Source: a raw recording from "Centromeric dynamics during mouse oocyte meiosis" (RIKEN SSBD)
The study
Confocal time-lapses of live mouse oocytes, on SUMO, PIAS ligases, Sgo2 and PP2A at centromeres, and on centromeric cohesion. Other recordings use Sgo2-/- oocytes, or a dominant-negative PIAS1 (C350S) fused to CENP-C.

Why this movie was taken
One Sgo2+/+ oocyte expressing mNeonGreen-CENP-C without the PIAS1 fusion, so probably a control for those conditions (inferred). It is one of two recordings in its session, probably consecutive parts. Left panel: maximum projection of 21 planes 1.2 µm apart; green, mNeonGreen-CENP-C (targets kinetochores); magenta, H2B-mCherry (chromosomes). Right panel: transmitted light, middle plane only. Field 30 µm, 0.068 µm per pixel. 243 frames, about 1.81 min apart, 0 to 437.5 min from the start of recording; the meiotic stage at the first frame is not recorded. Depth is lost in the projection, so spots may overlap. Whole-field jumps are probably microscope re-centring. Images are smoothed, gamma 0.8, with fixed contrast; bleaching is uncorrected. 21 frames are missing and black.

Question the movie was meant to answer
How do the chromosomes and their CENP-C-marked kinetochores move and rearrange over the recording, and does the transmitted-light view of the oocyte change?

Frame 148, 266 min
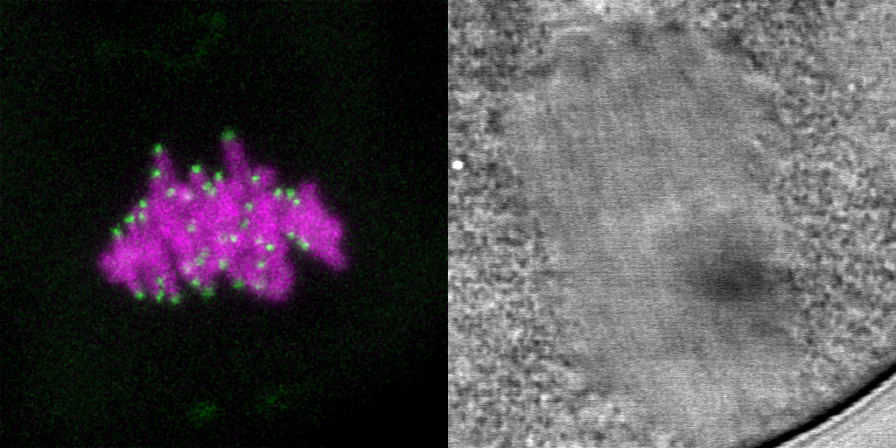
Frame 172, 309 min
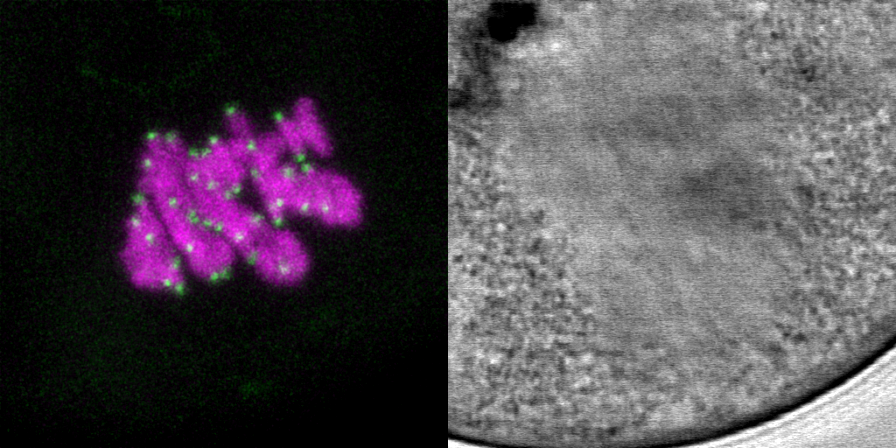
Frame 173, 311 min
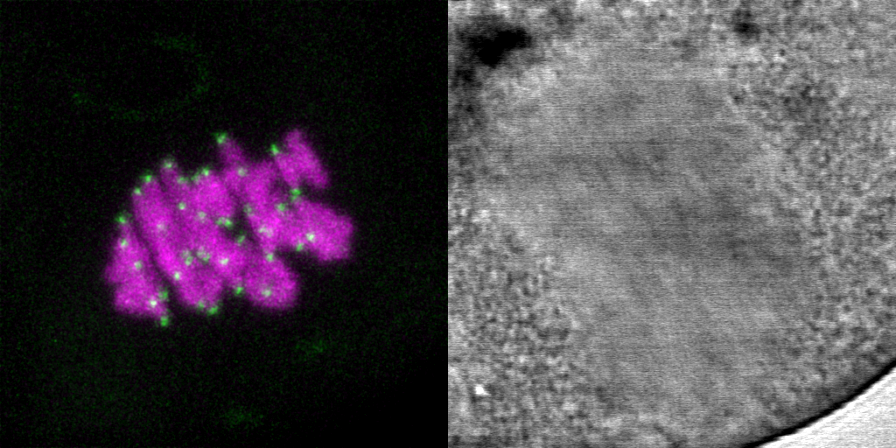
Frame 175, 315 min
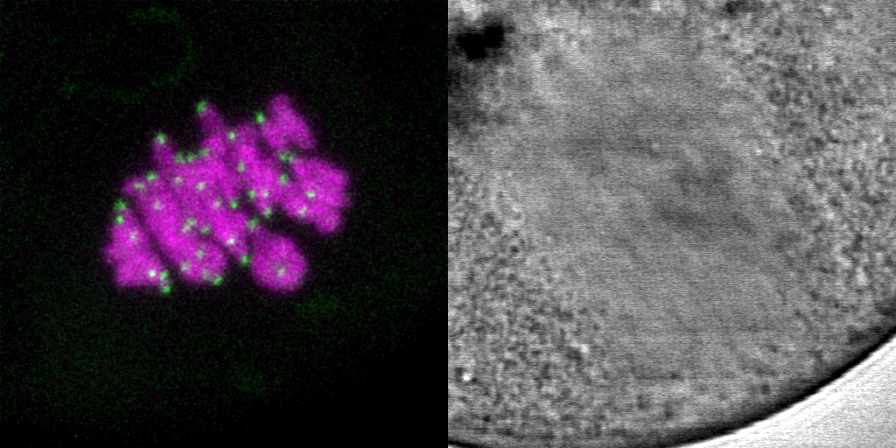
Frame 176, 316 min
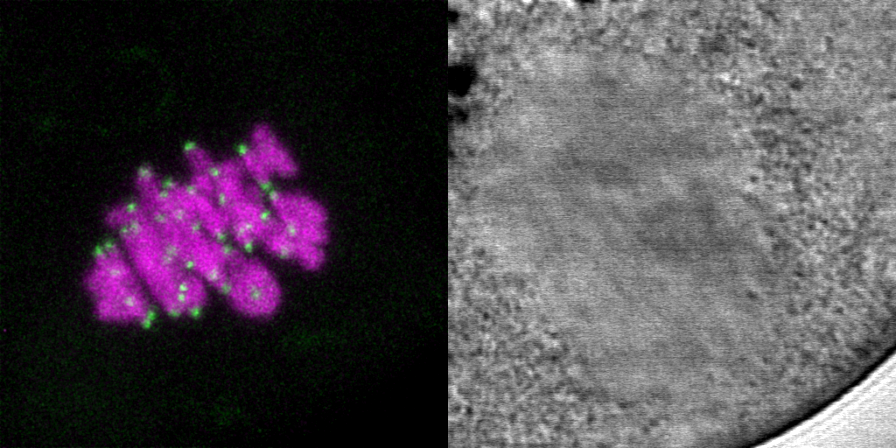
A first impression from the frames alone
The faint CENP-C arc at the inner pole opens into a ring, then flattens again. The notes call this signal an arc. From about 275 min, and most clearly at 309-324 min, it reads as a nearly closed ring, roughly 7-8 µm across. By 349-358 min it is a narrow loop, and by 387-400 min it is close to a line. The opening coincides with the oblique-looking plate and the shortened distance between the two poles' signals. The closing coincides with recovery of both. A flat ring of material around a broad, barrel-shaped pole, tipped toward the viewer and back, would produce exactly this (inference). If so, the movie contains its own measure of spindle tilt, and the ring's shape could show how much of the apparent plate loosening is only a change of view. Why mNeonGreen-CENP-C, or autofluorescence, should outline such a ring is unexplained. A large vesicle or membrane edge is the main alternative.

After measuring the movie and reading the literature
A tipping ring marks one oocyte spindle pole
In one living mouse egg cell, a faint green hoop at one end of the chromosome-separating spindle widens into an ellipse and narrows to a line once, roughly as expected if a flat ring tipped about 30 degrees towards the viewer and back, though there was no depth information to prove it.

Three tests that would settle this cannot be run here: fitting the ring in z-stacks, a tubulin or pericentrin label, and an uninjected oocyte. Tilt is therefore inferred from a projection, MTOC identity from position, and the source of the green light is unknown.

Mouse oocytes build a broad, barrel-shaped spindle without centrioles; gamma-tubulin rings at both ends are already published (PMC3777981). In this one oocyte faint green material flanks the chromosomes on both sides. On the side away from the oocyte surface it is a flat line at about 180-240 min, opens through a hook and a C, is an almost closed ellipse at about 307-345 min, and is a line again by 372 min. It shows in single unaligned frames, with little red counterpart, so averaging did not make it. Maximum projection hides depth but would not create a closing and flattening outline.

The ring's long axis stays near 9 µm while its short axis goes 2.1, 5.4, 2.3 µm; pole distance goes 25.3, 21.9, 24.5 µm; plate short width goes 8.7, 11.3, 9.2 µm; plate long width is unchanged. Ring dimensions taken from the first flat phase imply 26-31 degrees of tilt in the open phase and predict 21.7-22.7 µm and 10.9-11.6 µm, against 21.9 and 11.3 observed. The ring stays nearly perpendicular to the spindle axis. A sphere would not flatten to a line.

Evidence against is real. There is one well-resolved cycle; circular shifts give p about 0.04 for the plate and 0.16 for pole distance, and 12-frame differences correlate less (+0.57, -0.32). Explained variance is 62% and 69% to frame 224, and 38% for pole distance with the last frames included. Late, pole distance is about 2 µm short with the ring flat. At frames 143-172 the plate is 0.4-0.9 µm wider than predicted. An earlier patchy loop (frames 63-92) agrees only in direction. So at full opening the apparent plate loosening can be accounted for by viewing angle, but some real loosening and spindle shortening are not excluded.

Other oocytes: pole-flanking material in 3 of 4 long movies, of both Sgo2 genotypes; a partial C-shaped ring in 1 of 4; the full cycle in 0 of 4.

The source paper was not found in the open archive. This is a sighting of a known kind of structure. What may be new is its visibility in a CENP-C movie; its practical use is as a warning that projected plate width can change with spindle tilt.

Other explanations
1. Large vesicle or membrane edge (about 8%). For: thin outline; a dark transmitted-light smudge nearby at frames 181-199. Against: a sphere could not become a line with its long axis kept; no clear rim in the single transmitted-light plane (130 on ring, 135 inside, 132 outside, a check, weak evidence because that plane may miss it); perpendicular to the spindle axis. A flattened cisterna tied to the pole is not excluded.
2. Real ring deformation, spindle shortening and plate loosening instead of, or mixed with, tilt (about 12% as the main cause). For: late pole-distance loss with a flat ring; plate wider than predicted at frames 143-172; pole-distance correlation not significant by circular shift. Against: long axes of ring and plate hold while one angle predicts three quantities at full opening.
3. Processing artefact (<2%). Against: seen in single unaligned frames. Field-edge clipping touches 0-1% of ring pixels in frames 99-225 but 6-9% in 227-243, so late ring measures are less safe.
4. Green autofluorescence rather than the CENP-C fusion (about 30%; concerns signal identity, not shape). Red bleed-through is unlikely because red contrast is weak.

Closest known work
Nearest: PMC3777981 (opened): states that the mouse oocyte spindle is a barrel with gamma-tubulin ring structures at each end, and that mDia2 forms a wide ring overlapping them. Same: ring at a broad pole. Different: other markers, a vitrification study; in the passages read, no CENP-C and no ring used as a tilt gauge. What is left as new: only that such a ring can be seen in the green channel of a CENP-C movie and followed as it opens and flattens.
PMC4501430 (opened): live Cep192 imaging; MTOCs stretch into ribbons, fragment and merge into two poles. No pole ring or tilt in the passages read.
PMC8586017 (opened): CENP-V-GFP at MTOCs and spindle poles; a different protein, only similar in name.
PMC7253481 (opened): tdTomato-CENP-C in mouse oocytes; no pole signal in the passages found.
PMC12214816 (opened): spindle bipolarization; no such ring in the passages found.
PMC5797964 (opened): pole assembly; none of the searched ring or tilt terms matched.

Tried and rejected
The first automatic segmentation of ring and poles was dropped: it picked up the padded field edge and chromosome rim. The replacement uses hand-placed centres, so it is not blind to the expected ring; shifting them by 12 px did not change the result. In the first fit the ring diameter and band came from the whole movie, including open frames; refitting from frames 99-125 alone gave the ranges quoted. A lag scan peaked at zero lag. A transmitted-light counterpart was sought and not found. Bleaching was not modelled; the ring dims late.

